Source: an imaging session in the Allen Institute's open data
# A small turn of the eye changes which somatostatin cells a picture recruits

A mouse sits still while the same photograph flashes again and again. One inhibitory neuron in her visual cortex answers every flash strongly, and another answers weakly. Then her eye slips sideways. On the next flash the first cell has fallen quiet and the second has more than doubled its response. Nothing on the screen has changed.

Such exchanges, usually less stark, were common among the somatostatin (Sst) interneurons of this session. These cells are often pictured as pooling the activity of their neighbours and returning a blanket of inhibition. Here each had its own preferences among eight well-known pictures, and in 11 of 16 cells the favourite depended on where the eye was resting. The cells' calcium signals also depended on time in an unexpected way. They rose more at the second flash of a picture than at the first, and a pause weakened them when it might have been expected to refresh them, although the calcium indicator may contribute to both effects.

## The cells and the experiment

From other work, Sst cells are known to collect excitation from nearby pyramidal neurons and to inhibit those neurons' dendrites. Their excitatory inputs facilitate, meaning that they grow stronger during a train of spikes. Sst cells are themselves inhibited by another class of interneuron, the VIP cells. Experience matters too: in visual cortex, Sst cells respond more to a grating once it has become familiar (Hayden and colleagues, Journal of Neuroscience, 2021).

This Allen Institute session followed 19 Sst cells in the primary visual cortex of a five-month-old female mouse. They lay 275 micrometres deep, probably in lower layer 2/3. The calcium indicator GCaMP6f reported their activity 31 times a second. A response here means the rise in fluorescence after a flash, as a percentage of the cell's resting brightness.

The mouse had been trained to lick when a repeating picture changed, and had met these eight pictures in 21 earlier sessions. This was her first passive session, with the spout withdrawn and no reward. Her head was fixed, but she could run on a disc. For an hour, pictures appeared for a quarter of a second, separated by half a second of grey. The picture changed 356 times, and 174 flashes were left out. Five minutes of grey came before and after, and ten showings of a 30-second film ended the session.

She ran during only 11% of flashes. Changes of picture did not measurably alter her pupil or her speed. The session therefore shows a trained circuit in an animal that gave no sign of attending to the old task.

## 1. Each cell answers a few pictures

Sixteen of the 19 cells responded clearly to the flashes, and the numbers below refer to these unless stated otherwise. Their signal began to rise about 70 milliseconds after a picture appeared and peaked at about 260 milliseconds. The typical cell brightened by 20% for its best picture, with a range from 5% to 106%.

All 16 distinguished among the pictures. Typically only three of the eight drove a cell to more than half of its best response, and seven different pictures were some cell's favourite. The full group of 19 carried enough information to identify the picture on 69% of single flashes, against 12.5% by chance.

The cells had something in common as well. One picture evoked less than a third of the average response and was the weakest for nine cells. But the preferences of two cells were on the whole only loosely related, with a median correlation of 0.20. The probable explanation is that each Sst cell draws on its own sample of excitatory neurons, too restricted or too unevenly weighted for their preferences to average out.

## 2. Eye position changes the favourites

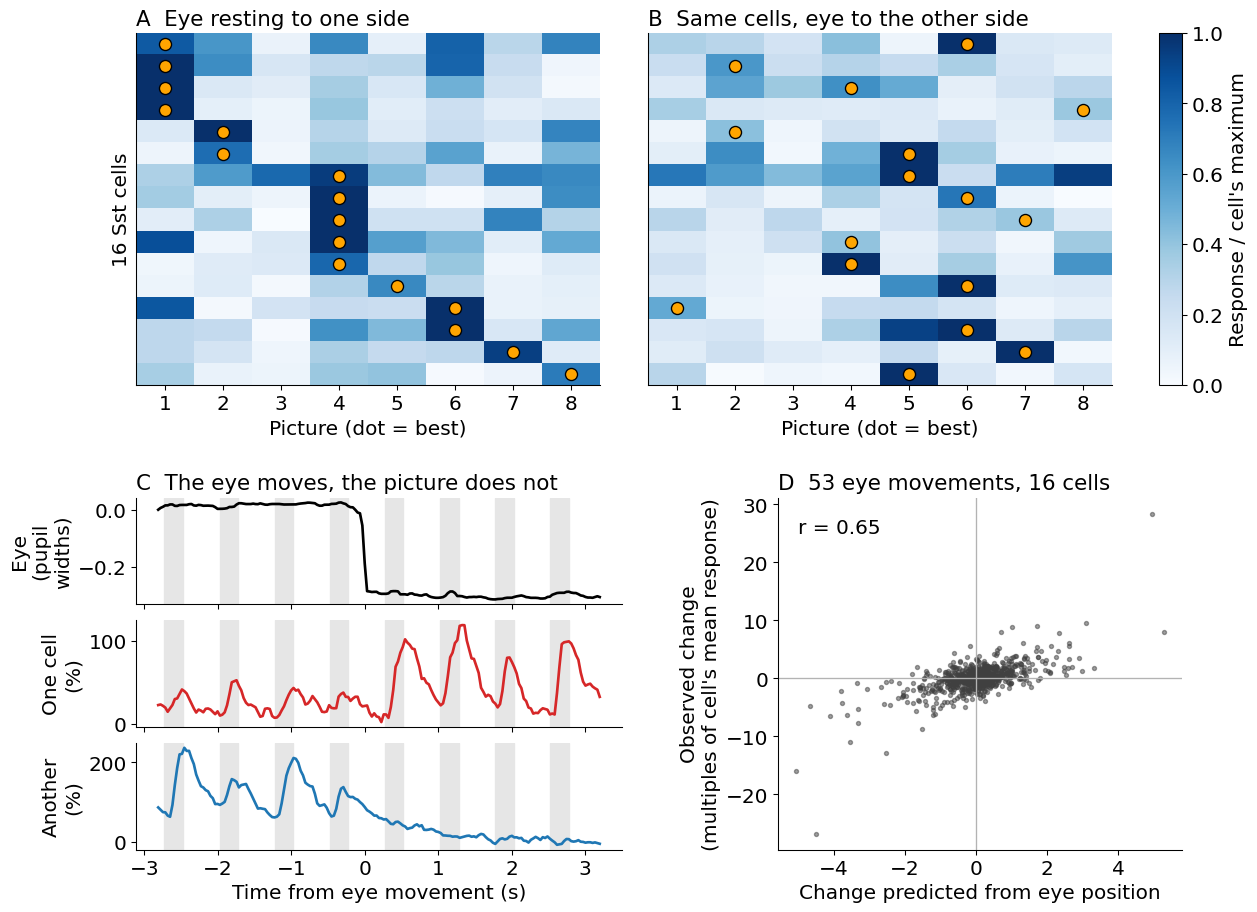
*A and B: responses of the same cells, in the same order, at two eye positions while the mouse was still. C: the clearest example of two cells changing in opposite directions; grey bars are flashes of one picture. D: each dot is one cell at one eye movement.*

The eye made about 190 sizeable horizontal steps during the hour. It typically held a position for about seven seconds, and sometimes for minutes. The third of flashes seen with the eye farthest to one side can be compared with the third seen farthest to the other. These two positions were only about a third of a pupil's width apart, and the pupil was the same size in both.

Between them, 11 of the 16 cells changed their best picture, where noise would typically have changed four. A cell's pattern of preferences repeated well at the same eye position, with a median correlation of 0.88. Across positions the correlation was 0.48, and it fell in every cell. The population's code, learned at one position, identified the picture on 71% of new flashes at that position and on 47% at the other.

The most direct evidence comes from 53 occasions when the eye jumped in the middle of a series of identical flashes. The cells changed their responses within the next two flashes, in the way predicted by their behaviour at those eye positions in other parts of the hour. Taking the 16 cells together, prediction and outcome agreed in direction for 50 of the 53 jumps, with an overall correlation of 0.65. The agreement was about as good for the 33 jumps made without running. Slow drift cannot produce such abrupt changes. The dependence on eye position also survived stronger removal of the glow from surrounding fibres, and shifts of the brain under the microscope did not reproduce it.

The effect has limits. Picture identity predicted 21% of the typical cell's flash-to-flash variation, and adding eye position raised this to 30%, so most variation remains unexplained. Simply letting each cell grow stronger or weaker with eye position reached 27%, although such scaling cannot change a favourite. One sharply selective cell answered its picture equally well wherever the eye pointed.

The likely mechanism is ordinary optics. Turning the eye slides a different part of the photograph over each cell's receptive field, the patch of retina that drives it. What is informative is that Sst cells preserve this sensitivity despite pooling many inputs. Even after weeks of familiarity, their responses seem tied to local features on the retina. A signal about eye position itself could also contribute, and receptive fields were not mapped here.

## 3. Over the hour, the cells change less than they seem to

Eight of the 16 cells had a different favourite in the second half-hour than in the first. Responses in the still mouse were also 17% larger in the last twenty minutes than in the first twenty. Either result could be taken for plasticity.

But the eye's average position had moved too. With the eye in the same place, preferences agreed well between the two half-hours, at a correlation of 0.82. Within a single half-hour but across eye positions, they agreed at only 0.56. Once eye position was allowed for, the growth in response shrank to 7%, with a 95% interval from a 4% loss to an 18% gain. The pupil was also 8% wider late in the hour, so greater arousal could explain as much of the growth as eye position does. More than 4,600 unrewarded flashes thus left the cells about as responsive as before. Any lasting effect of familiarity had presumably been established during training.

## 4. The second flash is the strongest

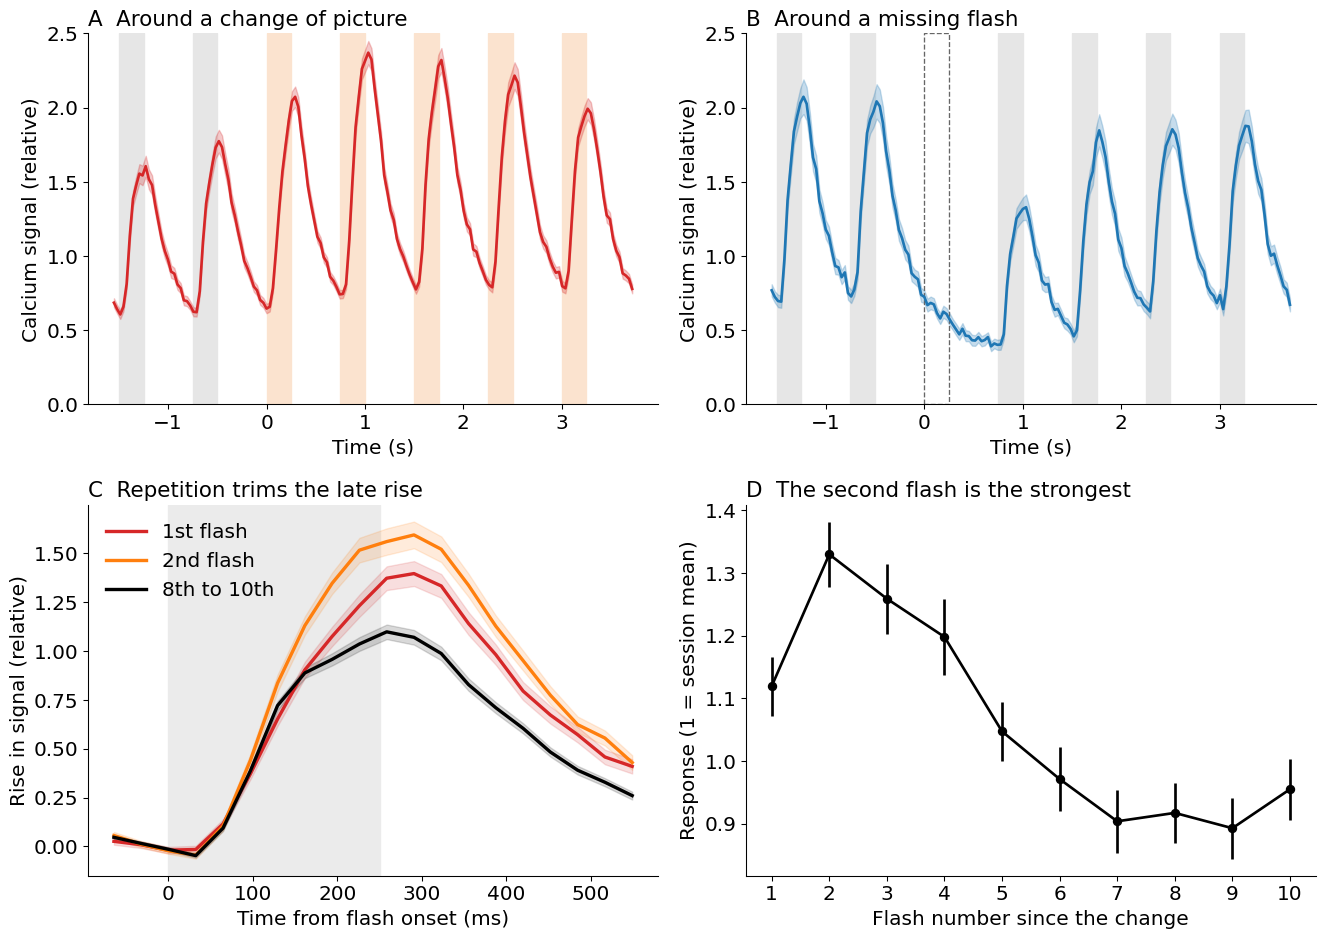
*Average of the 16 cells, each scaled to its own mean response. Shaded bars mark flashes, and the dashed box marks a missing one. Bands and error bars are standard errors.*

Many visual neurons respond most to a new stimulus and less to each repeat. These cells responded 19% more to the second flash of a picture than to the first (95% interval, 10 to 28%). Ten cells showed this individually, by margins from 24% to nearly 100%. Four showed no clear difference, and two did the opposite, losing about a quarter of their response at the second flash. The boost was present in both half-hours and was 14% when the mouse was still. It was clear for four pictures and weak or absent for the other four.

The third flash was almost as effective, and a slow decline followed. By the eighth to tenth flash, about six seconds after the change, responses were 31% below their second-flash peak. Compared with the first flash, they had lost only their later part. Over the first 150 milliseconds or so, the response to a new picture and the response to a much-repeated one were the same size. The further rise after that was 2.4 times larger for the new picture. As a result, every cell reached half of its peak later for a new picture, by about 23 milliseconds in the population average.

The early boost seems to follow each cell's own recent activity. When a preferred picture arrived after another picture that had also driven the cell, the first response was 114% of its usual size. After a less effective picture it was 85%. A cell's own response to the preceding picture predicted this carry-over in 15 of 16 cells, while the other cells' responses added nothing reliable.

Two processes probably overlap. One is a short-lived priming that bridges the half-second gap, for which facilitating synapses are a natural candidate. The other is a slower adaptation, perhaps of the recurrent cortical excitation that sustains the late response. Both strengthening and weakening forms of adaptation are known in the interneurons of this area (Heintz and colleagues, Nature Communications, 2022).

There is a serious rival for the priming. The indicator brightens more steeply when calcium is already raised, so leftover calcium could enlarge the second response without any extra spikes. This recording cannot exclude that. It is a poorer explanation for the slow decline, or for the two cells that did the opposite.

## 5. A missing flash weakens the next response

None of the 16 cells responded when an expected flash failed to come. Their signal simply went on falling. The effect appeared on the next flash, which evoked 25% less than the flash before the gap (95% interval, 15 to 35%). Over the same span in an unbroken series, the loss was only 6%. Allowing for the fading tail of the previous response raises the loss after a gap to 37%.

Fifteen of the 16 cells shifted in this direction, nine of them clearly. The loss was the same in the still mouse, and one flash later the response had largely recovered. If these cells were merely tired by repetition, the extra rest should have helped them.

Other work offers a circuit explanation. In mice performing this task, VIP cells ramp up between familiar pictures and climb higher still when one is omitted (Garrett and colleagues, eLife, 2020). They would be inhibiting Sst cells hardest just as the picture returns. Pyramidal dendrites might then be briefly freed from inhibition after a break in the rhythm.

However, this session does not require a signal of violated expectation. The response after a gap was 82% of its usual size in the typical cell, close to the 85% seen after a picture that drove the cell poorly. The gap may simply let the priming lapse, whether that priming lies in the synapses or in the indicator. VIP cells were not recorded.

## 6. Running amplifies the visual response

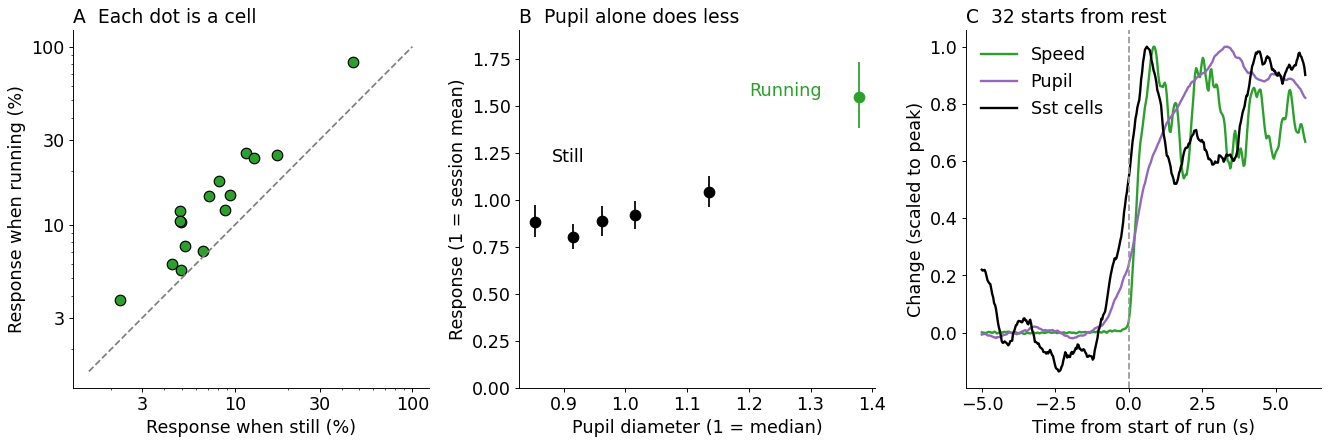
*A: mean flash responses; the dashed line marks equality. B: responses at five pupil sizes in the still mouse, and during running, with 95% intervals. C: averages around the start of a run. The Sst trace is smoothed over one flash cycle, which makes its rise look earlier.*

During running, the same pictures evoked responses 1.7 times as large (95% interval, 1.5 to 1.9). All 16 cells moved in this direction, 14 of them beyond chance. The gain remained after allowing for eye position or background glow, and it was, if anything, larger when the brain moved least.

Arousal without running did less. In the still mouse, responses with the widest pupils were 18% larger than with the narrowest. When only flashes seen with a dilated pupil were compared, running still added about a third. The pupil remained somewhat wider during running even then, so the two influences are not fully separated.

The cells gave no dependable warning of a run. Across 32 starts from rest, the pupil widened by about 4% in the last second before the disc turned. Sst activity rose in that second on only 17 occasions, no better than chance. In the two seconds after the start it was raised on 25.

Running raised the typical cell's average signal by 5.4 percentage points during the pictures. On the grey screen the mouse made only three short runs, 16 seconds in all, and the signal rose by about two points in two of them and fell by one in the third. Larger Sst responses during running are well established (Pakan and colleagues, eLife, 2016; Dipoppa and colleagues, Neuron, 2018). The latter study also found an increase on grey, which these few runs can neither confirm nor exclude. A scheme in which running only shuts Sst cells down through VIP cells does not fit this session. More probably, stronger excitation from the pyramidal population outweighs that inhibition.

## 7. A film drives the typical cell for longer, but no harder

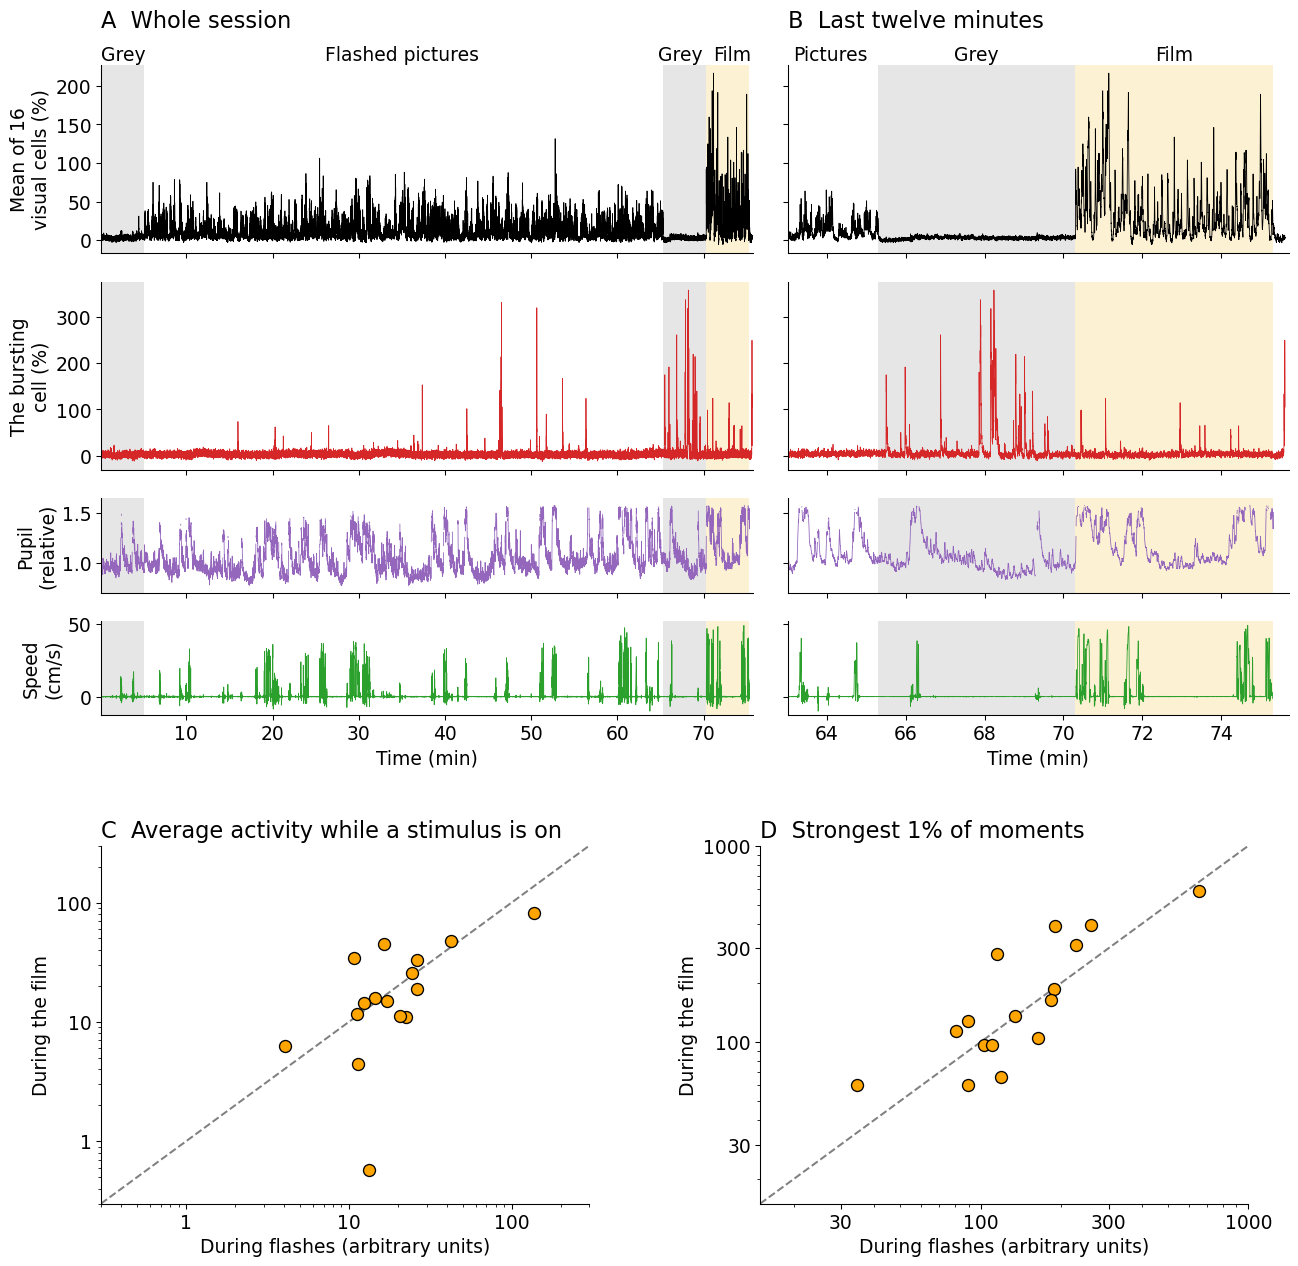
*A and B: the 16 visual cells are nearly flat on grey and brightest during the film. One neighbour is most active during the final grey period. Gaps in the pupil trace are moments when tracking failed. C and D: each visual cell's activity in the still mouse, allowing for the slow fading of its calcium signal; dashed lines mark equality.*

On the grey screen the visual cells produced almost no detectable calcium events, about one fortieth of their level during the pictures. Steady low-rate firing could have gone unseen. The film produced the largest signals of the session. With the mouse still, 15 of the 16 cells had a higher average signal during the film than in the last ten minutes of flashes, typically by 2.5 times, and the peaks were about twice as high as in the picture hour.

The length of the stimulation is enough to explain both differences. The film was continuous, whereas the pictures filled only a third of the time. The calcium signal also takes about 0.3 seconds to fade, so it builds higher under sustained input than it can during one brief flash. Allowing for this, the typical cell's estimated activity during the film was 1.05 times its activity during a flash, and the strongest moments of the two were equal. Moment for moment, long-familiar photographs drove these cells about as hard as a moving scene.

Individual cells did differ. Two were about three times as active during the film as during a flash, and one was hardly driven by it. Each cell followed its own repeatable time course, with a median correlation of 0.91 between the averages of alternate showings. As with the pictures, the differences probably reflect which features fell on each cell's receptive field.

## 8. One cell bursts independently of the others

One of the three remaining cells had no convincing response to the pictures. Its activity was unrelated to that of the visual cells, with correlations no greater than 0.04, against a typical 0.33 among those cells. It produced rare bursts, reaching 350% above rest, with no accompanying jolt of the brain.

By the end of the film it had made 27 peaks that at least doubled its brightness, grouped into about 15 episodes. None came in the first 35 minutes, which included the opening grey screen, although smaller bursts appeared from 16 minutes onward. Nine came in the second half-hour of pictures, while its neighbours were ordinarily active. Sixteen came in the five minutes of grey that followed, and two during the film. A blank screen alone was therefore not enough. The cell's bursts grew late in a long, uneventful session, and were most frequent once the pictures stopped. Two more came in the last seconds of the recording, after the film.

A rare type of Sst cell, marked by the gene Chodl, sends long-range axons and is active during low arousal ("Neocortical long-range inhibition promotes cortical synchrony and sleep", Nature, 2026). This cell could be one, but that is a guess. The mouse was still for 26 of the 27 peaks, yet she was still most of the time anyway. Neither that association nor the slightly small pupil at those moments exceeded chance.

The other two cells barely answered the pictures but were capable of activity. One followed parts of the film. The other stayed nearly flat for 75 minutes, then more than doubled its brightness seconds after the film ended, when the screen probably went dark. Two further cells brightened strongly in those seconds, but the event happened only once.

## What the session suggests

In this one mouse, Sst activity seemed specific to the picture as it fell on the retina. Eye position helped to decide which cells responded, while running and the last few seconds of stimulation set how strongly. The cells' output was not measured. If it follows their calcium, then the dendrites of nearby pyramidal neurons receive inhibition from a changing cast of Sst cells, partly recast by shifts of gaze even when the scene is thoroughly familiar.

